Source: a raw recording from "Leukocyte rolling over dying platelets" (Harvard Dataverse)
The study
Leukocytes are perfused through flow chambers over surface-bound platelets, dying or healthy, at several shear rates, to assess binding kinetics and interaction strength.

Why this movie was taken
It is recording 2 of 8 made in sequence in one 300 µm wide channel (shear 100, 100, 300, 300, 300, 600, 1800, 1800 per second), starting 4 min after the first. Shear here is 100 per second, from the file name. 'Spread' is inferred to mean spread platelets, probably the healthy condition; this is not stated. Notes list 100 µg/ml fibrinogen, presumably the coating. Species, leukocyte subtype and platelet treatment are unknown. Single-panel DIC transmitted light, no fluorescent marker: large round cells are leukocytes and small surface bodies are platelets (inferred from size). Flow runs bottom to top (inferred). 40x objective, 0.324 µm per pixel, field 218 x 166 µm; 126 frames over 124.4 s, 1 s apart (first interval 0.4 s). Exposure is 80 ms, so free-flowing cells may streak. Time of flow onset is unknown. All frames are kept, downscaled, at one fixed contrast. The brighter first frame, whole-field brightness shifts and clipped highlights are acquisition artefacts. The recording was not chosen for its content and may be uneventful.

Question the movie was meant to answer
How, if at all, do leukocytes interact with the platelet-covered surface at this shear rate, and how do any such cells move over time?

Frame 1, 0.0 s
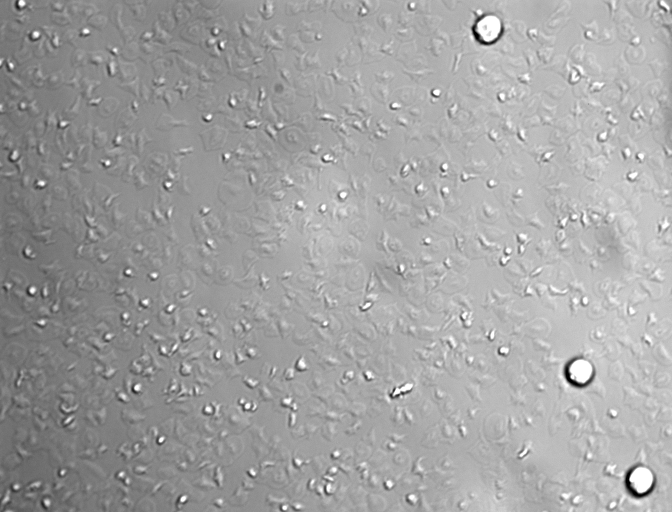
The surface is a carpet of platelets, probably held on fibrinogen through integrin αIIbβ3, with leukocytes perfused over it. The platelets are at mixed stages of spreading. Many are flattened into thin discs with faint rounded margins, some with a raised centre where the organelles gather, others are angular or spiky with filopodia-like projections, and some remain compact and refractile. Bare gaps lie between them, so coverage is dense but incomplete.

In other work, activated platelets expose P-selectin, which binds leukocyte PSGL-1 through fast, force-sensitive bonds. These let a cell tether and roll, while the leukocyte integrin Mac-1, binding platelet GPIb or fibrinogen, can bring it to arrest. The experiment asks how well such bonds form and hold at 100 per second, a low shear. No molecule is labelled here, so the receptors must be inferred from motion.

Three leukocytes, each about 9 µm across, are in view. They are round and sharp-edged, without flattening or an obvious leading edge. A free cell near the wall should travel tens of micrometres during the 80 ms exposure, so these are probably already slowed or held by the surface. One frame cannot separate rolling from firm arrest.

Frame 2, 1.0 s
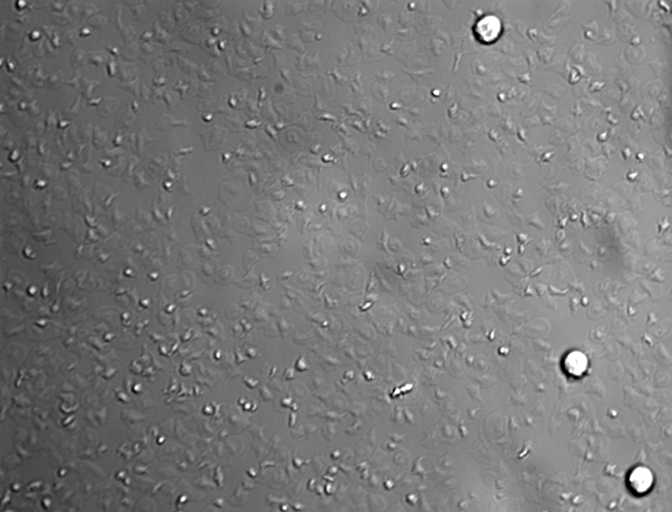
One leukocyte is creeping downstream while the other two stay where they are, so the surface is holding cells in at least two ways. The mover advances about 3 µm, mostly along the flow with a slight sideways drift. That is roughly 3 µm/s by the label, or about 7 µm/s if the first interval was really 0.4 s. A free cell this close to the wall should travel at hundreds of micrometres per second, so bonds are almost certainly braking it.

This fits rolling, in which bonds break at the rear as new ones form ahead, probably PSGL-1 with platelet P-selectin. The sideways step may reflect unevenly placed platelets. Small bumps now show at its upstream edge, either platelets it has just uncovered or material on its own surface. Turning of the cell is not proven.

The two stationary leukocytes may be firmly arrested or only pausing. The platelets hold their positions and shapes.

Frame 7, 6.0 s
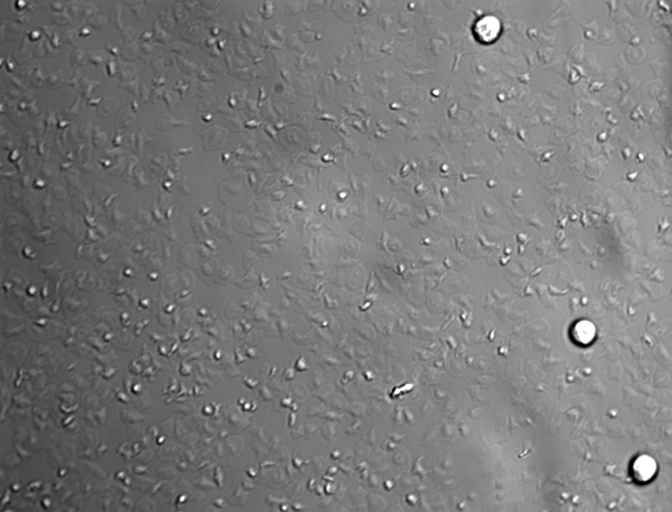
The leukocytes are moving by stop-and-go rolling, as expected if a few short-lived bonds hold each cell at any moment. The fastest cell crept about 3 µm in three seconds, jumped roughly 5 to 6 µm in the next second, then slowed to about 2 µm/s. A likely reading is that its rear bonds failed before new ones braked it.

The bumps at its upstream edge are now clearly compact surface platelets, which stay put as it leaves. It lingered beside them before jumping, so they may have been anchors, possibly through long membrane tethers too thin to see here.

One leukocyte that I called stationary was only pausing or moving very slowly, since it has now advanced about 4 µm, partly in a small step. The farthest downstream cell has not moved, consistent with firmer adhesion, perhaps by integrin. All three remain round, and the platelets resist detachment.

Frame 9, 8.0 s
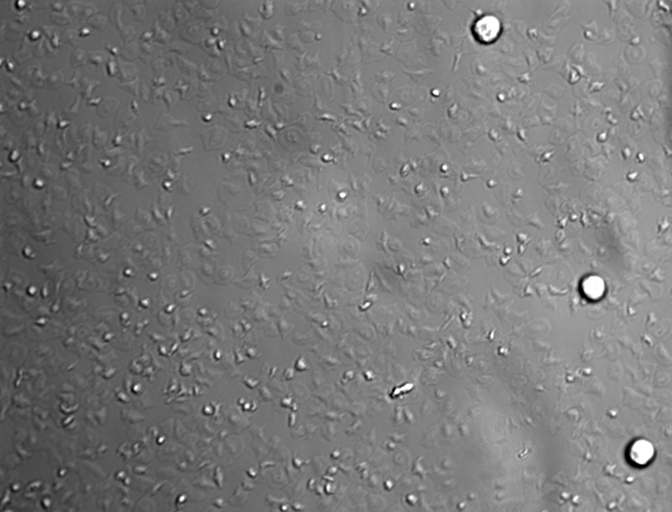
The two mobile leukocytes roll on in irregular steps, out of phase, so the flow is not pushing them in unison; each cell's own bonds probably set its timing. The faster one jumps about 9 µm in the first second, then about 6 µm in the next. At 7.0 s its upstream edge is smeared while the surface platelets stay sharp, suggesting it was moving during the exposure, although a slight lift off the surface could also blur it. Even this burst is far slower than free flow, so some braking persists.

By 8.0 s it has passed over a pair of compact platelets, which stay put and now border its upstream edge. This repeats the earlier arrangement and modestly supports such platelets as anchors.

The other mover advances about 1.5 µm, then 4 µm. Internal markings change in both movers, which hints at turning, but remain the same in the arrested cell, which still has not moved.

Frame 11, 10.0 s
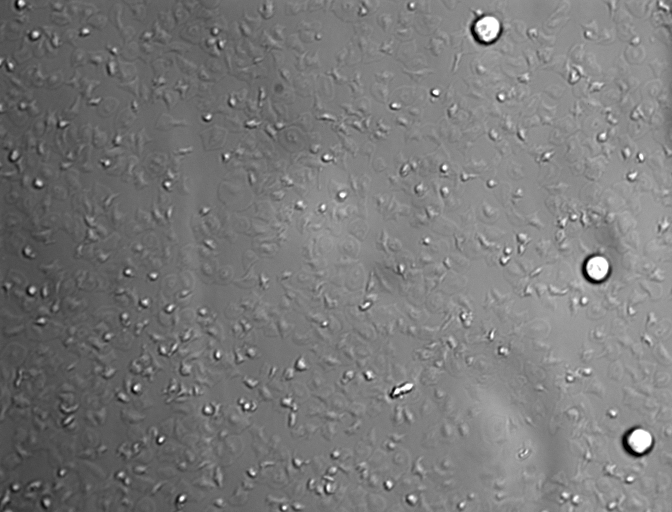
The faster leukocyte has slipped and been braked again, while the slower one creeps steadily, so bond turnover still sets a different rhythm for each cell in the same flow. The faster cell jumps about 5 to 6 µm in the first second, leaving the pair of compact platelets behind, then slows to about 1 µm in the next. It slows several micrometres past the pair, with no compact platelet at its upstream edge. This weakens my idea that such platelets are needed as anchors: flatter spread platelets or fibrinogen may brake it, although an unseen tether could still reach back.

The slower cell advances almost 2 µm in each second, suggesting more even replacement of bonds. The two also drift slightly in opposite sideways directions, pointing to local attachments rather than a cross-current. New dark marks appear inside the faster cell, consistent with turning but not proof. The third leukocyte remains arrested, and the platelets stay in place.

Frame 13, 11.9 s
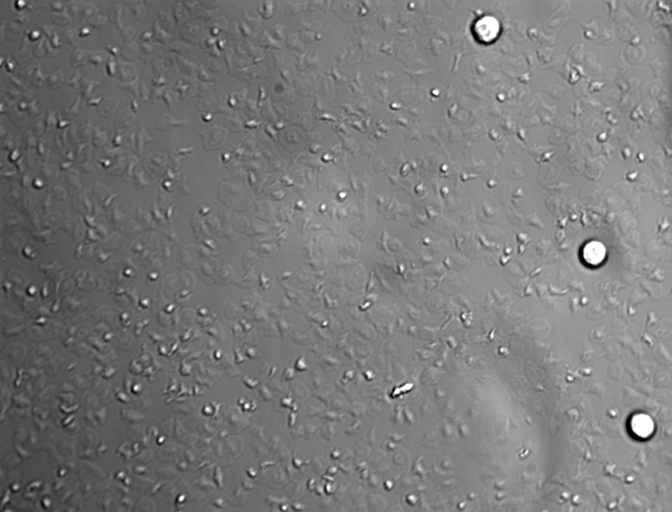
The two mobile leukocytes have exchanged rhythms, so the difference between them is not a fixed property of either cell. The one I called faster now creeps evenly, about 2.5 µm in each second, as if new bonds form ahead about as regularly as old ones fail behind. The one I called slower, and thought had steadier bond replacement, steps nearly 4 µm in the first second and then only about 1 µm in the next. Local platelet patchiness or chance failure of a few bonds could each produce this switch.

Internal markings in the evenly creeping cell rearrange between seconds. A 9 µm sphere rolling without slip would turn roughly 30° per second at this speed, so the change fits rolling but does not exclude sliding. The two cells also keep drifting slightly in opposite sideways directions.

The third leukocyte holds both its position and its internal pattern, so it is neither advancing nor visibly turning. The platelets remain attached where the rollers have passed.

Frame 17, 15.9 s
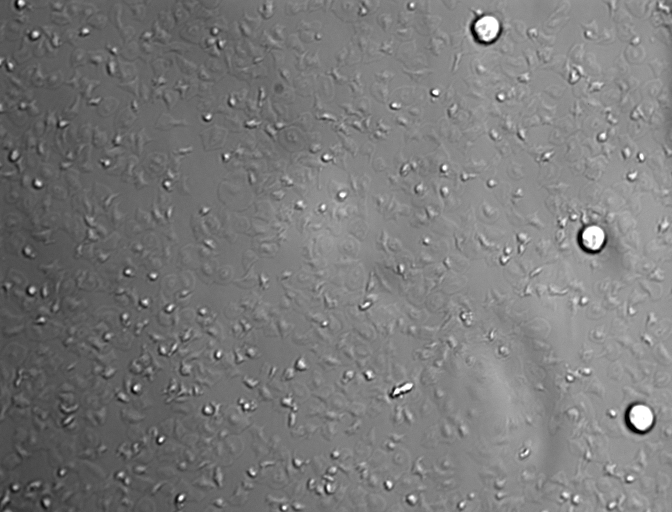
Both mobile leukocytes slow down while staying round, so the surface is now braking them more effectively. The cell that was creeping evenly advances about 2 µm in the first second, then about 1.4 µm, then only 0.7 to 0.8 µm in each of the last two. The other moves about 1 µm, then near 0.5 µm per second. Neither stops or jumps.

Each may be gathering more simultaneous bonds as its contact lasts longer, or integrins may be starting to assist the presumed selectin bonds. Because both slow together, a small drop in flow could also explain it; nothing here measures flow.

The faster cell uncovers a small platelet at its upstream edge and now nears a compact cluster downstream, but it slowed before reaching that cluster. Its internal marks change less as it slows, as expected for slower turning, though sliding remains possible. The third leukocyte stays arrested, and the platelets stay attached.

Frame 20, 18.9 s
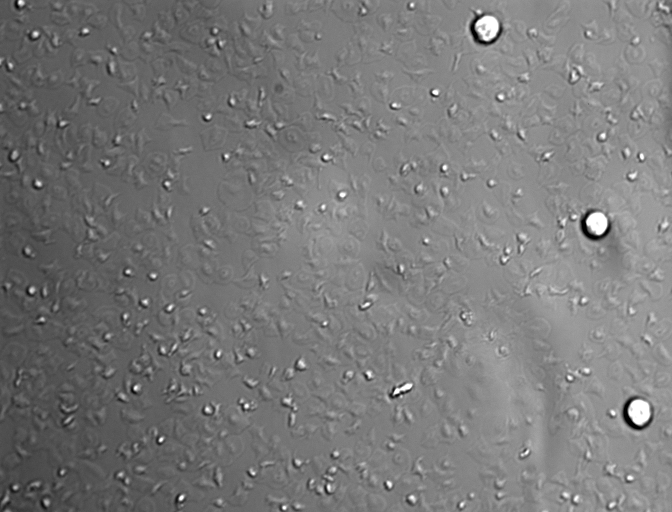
The braking seen earlier is loosening for one leukocyte but not the other, so it was not a lasting move toward arrest. The faster cell advances about 0.7, then 1.3, then 2.5 µm in successive seconds. The slower one barely moves, steps about 1.2 µm, then nearly stops again. This divergence makes a shared change in flow a poorer explanation for their present speeds than each cell's own bond turnover, though it cannot settle the earlier slowdown.

The faster cell speeds up as it reaches the compact platelet cluster and overlaps part of it, so these platelets do not brake it on contact, further weakening my idea that they are special anchors. Its inner marks change as it accelerates, again consistent with turning.

At 17.9 s, faint streaks tens of micrometres long, parallel to the rolling path, are probably free cells passing above the surface. Such lengths in 80 ms imply roughly 1 mm/s, confirming brisk flow and how strongly adhesion slows the bound cells. The third leukocyte remains arrested, and the platelets hold.

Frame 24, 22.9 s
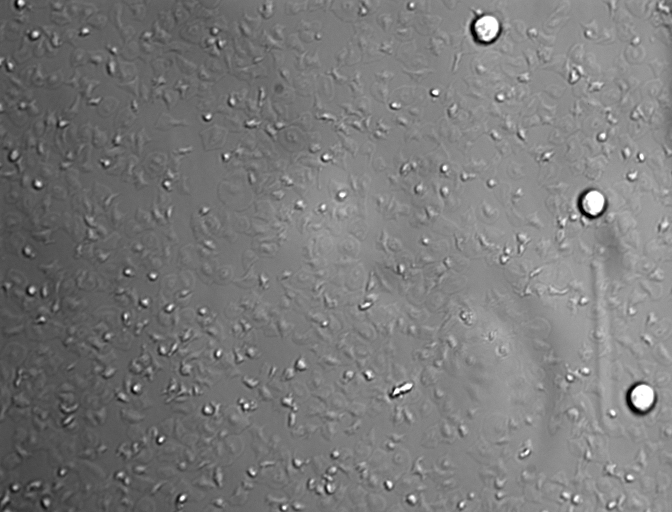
The two rolling leukocytes remain out of step, which again points to each cell's own bonds setting its pace. The downstream roller, the one overlapping the platelet cluster, creeps about 1 µm in the first second, then 1.5 to 2 µm in each of the next two, then about 2.5 µm with a clear sideways step. It uncovers small compact platelets at its upstream edge, and these stay put.

The upstream roller stands still for two seconds, then moves about 2.5 µm in each of the next two. This cell can therefore pause and resume at unchanged shear, so its pause was reversible. A few bonds probably outlasted the load and then failed together; lasting integrin arrest would not fit.

At 22.9 s a streak about 60 µm long, including the object's own length, implies a free cell or particle moving at roughly 0.65 mm/s. At the nominal shear, that puts its centre 6 to 7 µm above the surface, so a 9 µm leukocyte would clear the platelets by only about 2 µm, still probably too far for its microvilli to tether. No new leukocyte has bound in view. The third stays arrested, with its inner pattern unchanged.

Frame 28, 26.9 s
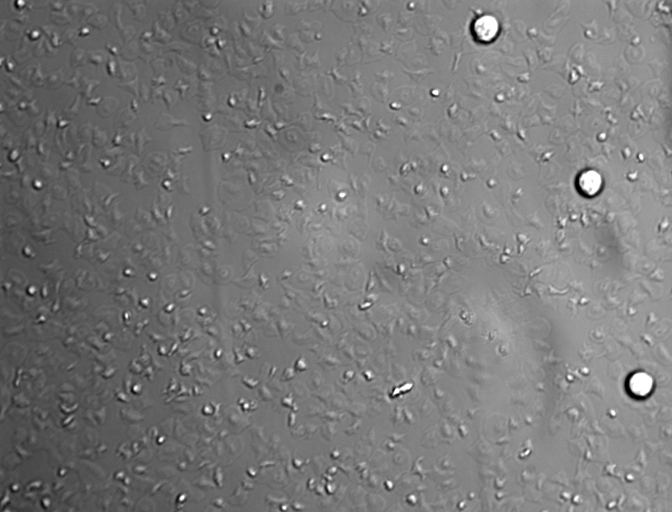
Both rollers now creep without stopping or jumping, as if each keeps enough bonds to limit every slip. The downstream roller advances about 1.5, 1.9, 2.2 and then 1.2 µm in successive seconds, the upstream one about 1.2, 0.7, 0.8 and then 1.7 µm. Each slows as the other speeds up, so bond turnover in each cell still explains their pace better than changing flow.

The downstream roller leaves the compact platelet cluster entirely behind. It speeds up as it clears the cluster, then slows beyond it over flatter platelets. The flat platelets or exposed fibrinogen probably supply enough adhesion for rolling, although an unseen rear tether remains possible. Its shifting inner marks again fit turning.

At 25.9 and 26.9 s, faint streaks about 40 and 85 µm long suggest objects passing at roughly 0.5 and 1 mm/s, and no new leukocyte appears bound afterward. The third leukocyte stays arrested, and the platelets crossed by the roller remain attached.

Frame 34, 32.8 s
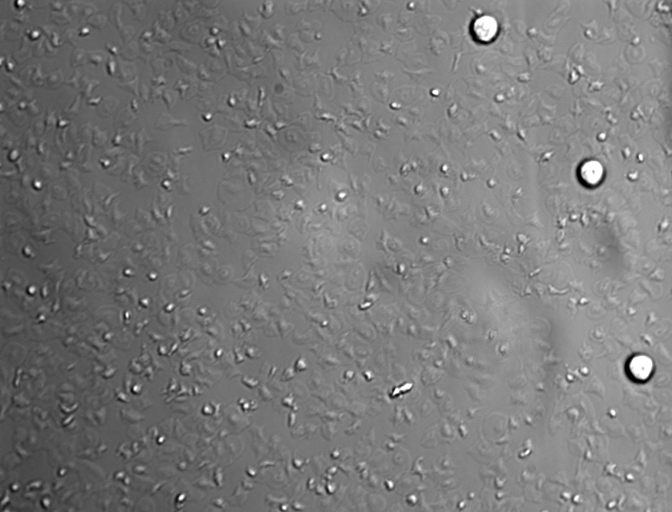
The downstream roller now stops completely, showing that this cell too can pause reversibly. It holds its place for about two seconds, barely moves in the third, then steps about 1.5 µm and creeps on at about 0.7 µm/s. The upstream roller keeps moving throughout at roughly 0.5 to 1 µm/s, so a halt in flow cannot explain the pause. A few well-loaded bonds probably held the paused cell until some failed. Its inner marks change little while it is stopped and shift once it moves, consistent with turning.

The pause occurs over flatter platelets, about 10 µm past the compact cluster, so spread platelets or exposed fibrinogen can probably hold a cell, although a long rear tether remains possible.

The upstream roller shifts about 1 µm sideways and then returns, perhaps pulled by successive off-centre bonds. Both rollers now average 1 µm/s or less, slower than their early bursts, but they remain round and mobile. The third leukocyte stays arrested, no new cell binds, and the platelets stay attached.

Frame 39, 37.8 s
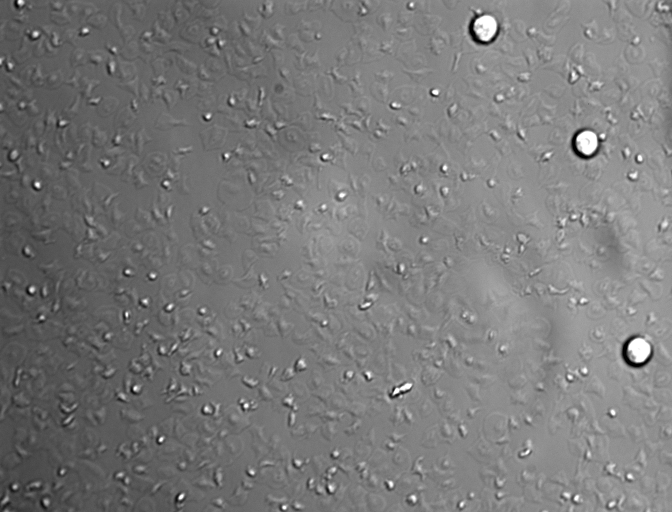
The downstream roller breaks out of its near-stop into a stepwise slide, as expected when a few load-bearing bonds fail and new ones only partly catch it. It hardly moves at first, creeps about 1 µm, jumps almost 4 µm, slows to about 1.5 µm, then jumps about 3.5 µm with a slight sideways shift. It makes that last jump while passing beside a compact platelet, again without being slowed, and leaves behind flat platelets that stay attached. Its inner marks rearrange with the jumps, consistent with turning.

The upstream roller creeps at roughly 0.4 to 1.2 µm/s and stays near 0.8 µm/s while the other first jumps, so that jump was not a shared flow surge. Both speed up in the final second (the upstream cell to about 2 µm/s), where coincidence and a small flow change cannot be separated. A streak roughly 85 µm long or more at 36.8 s suggests brisk flow, near 1 mm/s, overhead.

These renewed slips argue against steady progress toward arrest. The third leukocyte remains arrested, and no new cell binds.

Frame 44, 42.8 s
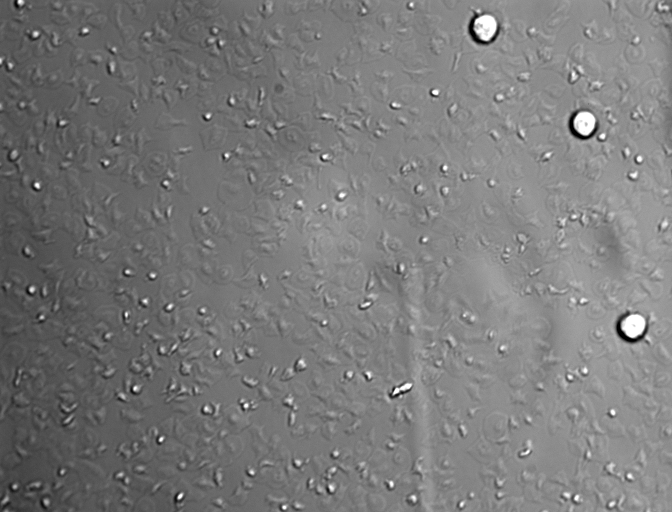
The two rollers stay bound but mobile, each brief slip caught within a few micrometres by fresh bonds. The downstream roller advances about 2.5 µm, nearly stalls for two seconds (0.5 to 0.7 µm/s), then resumes at about 1.2 µm/s. The upstream roller instead creeps at about 1 µm/s, slips 2.5 µm while the other is nearly stalled, slows, and slips again. Their mismatch again favours independent bond turnover over flow changes. The upstream roller uncovers a small compact platelet at its edge, and that platelet stays attached.

At 38.8 s a well-defined streak about 40 µm long ends beside the upstream roller, implying a free cell at roughly 0.5 mm/s, low enough to pass close to it or even brush it. The roller shifts slightly sideways, but contact is not shown. In other work, bound leukocytes can capture passing ones; here no new cell appears afterward. Later, higher-speed streaks also leave none bound. The third leukocyte remains arrested.

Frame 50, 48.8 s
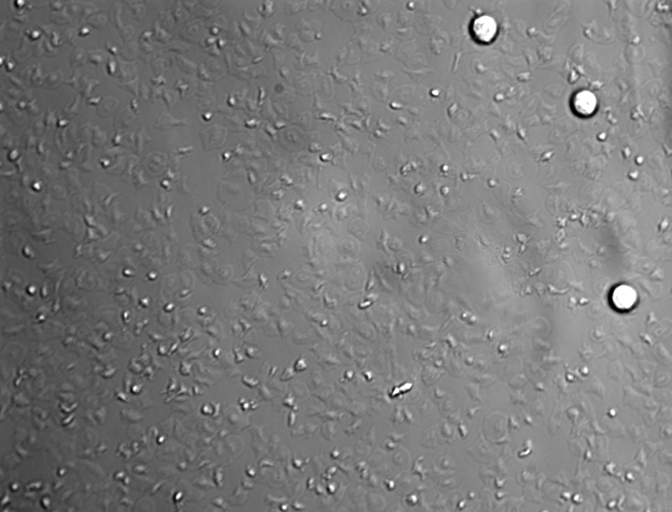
The upstream roller loses and regains its grip in one larger slip, while the downstream roller creeps on, so each cell's braking probably still depends mainly on its own few bonds. The upstream cell slows from about 1.6 µm/s to roughly 0.5 to 0.7 µm/s, begins to move sideways, then slips about 4 µm obliquely and is braked again to 2 and then 0.9 µm/s. Its total sideways shift is nearly 3 µm. A probable cause is failure of off-centre bonds, letting the cell swing around those remaining.

The downstream roller moves at only 0.7 to 1.8 µm/s, but its speed doubles, from about 0.7 to 1.4 µm/s, in the second of that slip. The two also slow together beforehand, so a small change in flow may have helped to time the slip, although it cannot explain why only one cell moved so far.

At 45.8 s a streak begins just downstream of this roller and runs out of view, implying a free cell at 0.4 mm/s or more. It neither dislodges the roller nor visibly binds. The third leukocyte stays arrested, and uncovered platelets stay attached.

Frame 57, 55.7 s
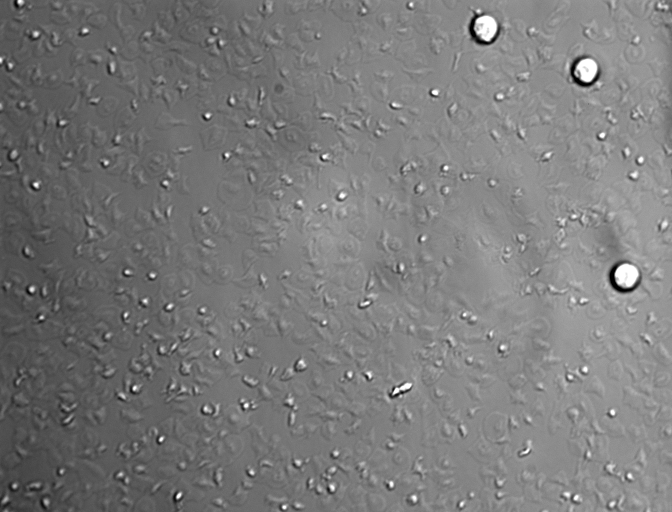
The downstream roller meets a group of angular platelets and is slowed but not stopped, so the bonds it has there still turn over. It advances almost 3 µm in the first second, drops to about 0.7 to 1 µm/s as its leading edge reaches and begins to cover the group, then creeps across it at about 1 µm/s before quickening to roughly 2 µm/s. This modestly revives the idea that raised platelets can add braking, perhaps through more P-selectin or contact area. However, it had passed over an earlier cluster without slowing, and similar slowdowns occurred over flatter platelets, so chance bond turnover remains sufficient.

The upstream roller creeps at 0.4 to 1.1 µm/s, with no matching slowdown when its neighbour meets the platelets, until it moves about 2 µm in the last second. Both cells are quicker at the end, where a small flow change cannot be excluded. Inner marks change in both rollers, consistent with turning. The third leukocyte remains arrested, no new cell binds, and the platelets hold.

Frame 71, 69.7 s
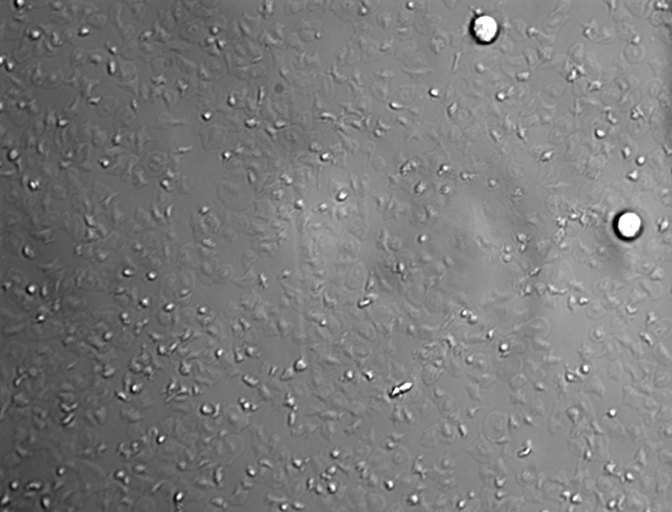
A new leukocyte is briefly held on the surface, and the downstream roller lets go of its slow pace and leaves. At 63.7 s another round leukocyte sits immediately downstream of the arrested one, rim against rim, though it was absent one second earlier and is gone one second later. Its outline is almost as crisp as the arrested cell's, so it was nearly still during the exposure, unlike the streaking free cells. In other work, adherent leukocytes catch passing ones through L-selectin and PSGL-1 [PMC6527602]; that, or a short tether to platelets in the sheltered wake of the arrested cell, would explain the stop. The bonds did not last.

The downstream roller averages about 2.7 µm/s as it leaves the angular platelets, slows to about 1.5 µm/s, then slips 6 to 7 µm in each of its last two seconds and is out of view by 64.7 s. Whether it later detached cannot be seen. The platelets it crossed remain attached, consistent with bonds to the leukocyte failing before the platelets' hold on the surface.

The upstream roller slows to 0.4 to 0.7 µm/s, quickens to about 2 µm/s with a sideways step near 63.7 s, then travels at 0.8 to 1.7 µm/s. Its net 16 µm in 14 s shows sustained rolling. Both rollers quicken together, so a brief flow change may contribute. The third leukocyte keeps its place. A streak about 100 µm long at 59.7 s suggests a free cell at more than 1 mm/s.

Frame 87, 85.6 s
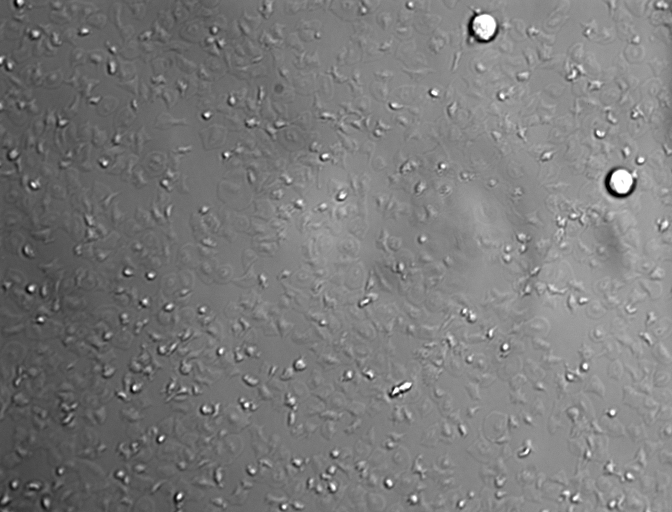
The remaining roller stays in sustained rolling but is nearly halted when it meets a compact, angular platelet. It advances at about 0.9, then 1.6, then 1.0 to 1.2 µm/s until its leading edge reaches and partly covers this platelet, drops to roughly 0.2 µm/s, and then creeps obliquely past at about 0.6 µm/s, leaving the platelet attached at its side. Extra bonds, or simply a raised obstacle deflecting the cell, could explain this. It again modestly favours raised platelets as brakes, though similar pauses occurred over flatter ones.

The arrested leukocyte may have shifted about half a micrometre downstream, mostly after 77.6 s, and a small bump now shows at its upstream side. This is near the limit of measurement, but suggests slow bond rearrangement within a very firm hold rather than release.

At 72.6 s a streak about 60 µm long implies a free cell moving at roughly 0.75 mm/s, so flow continues there; no new leukocyte binds, and the platelets hold.

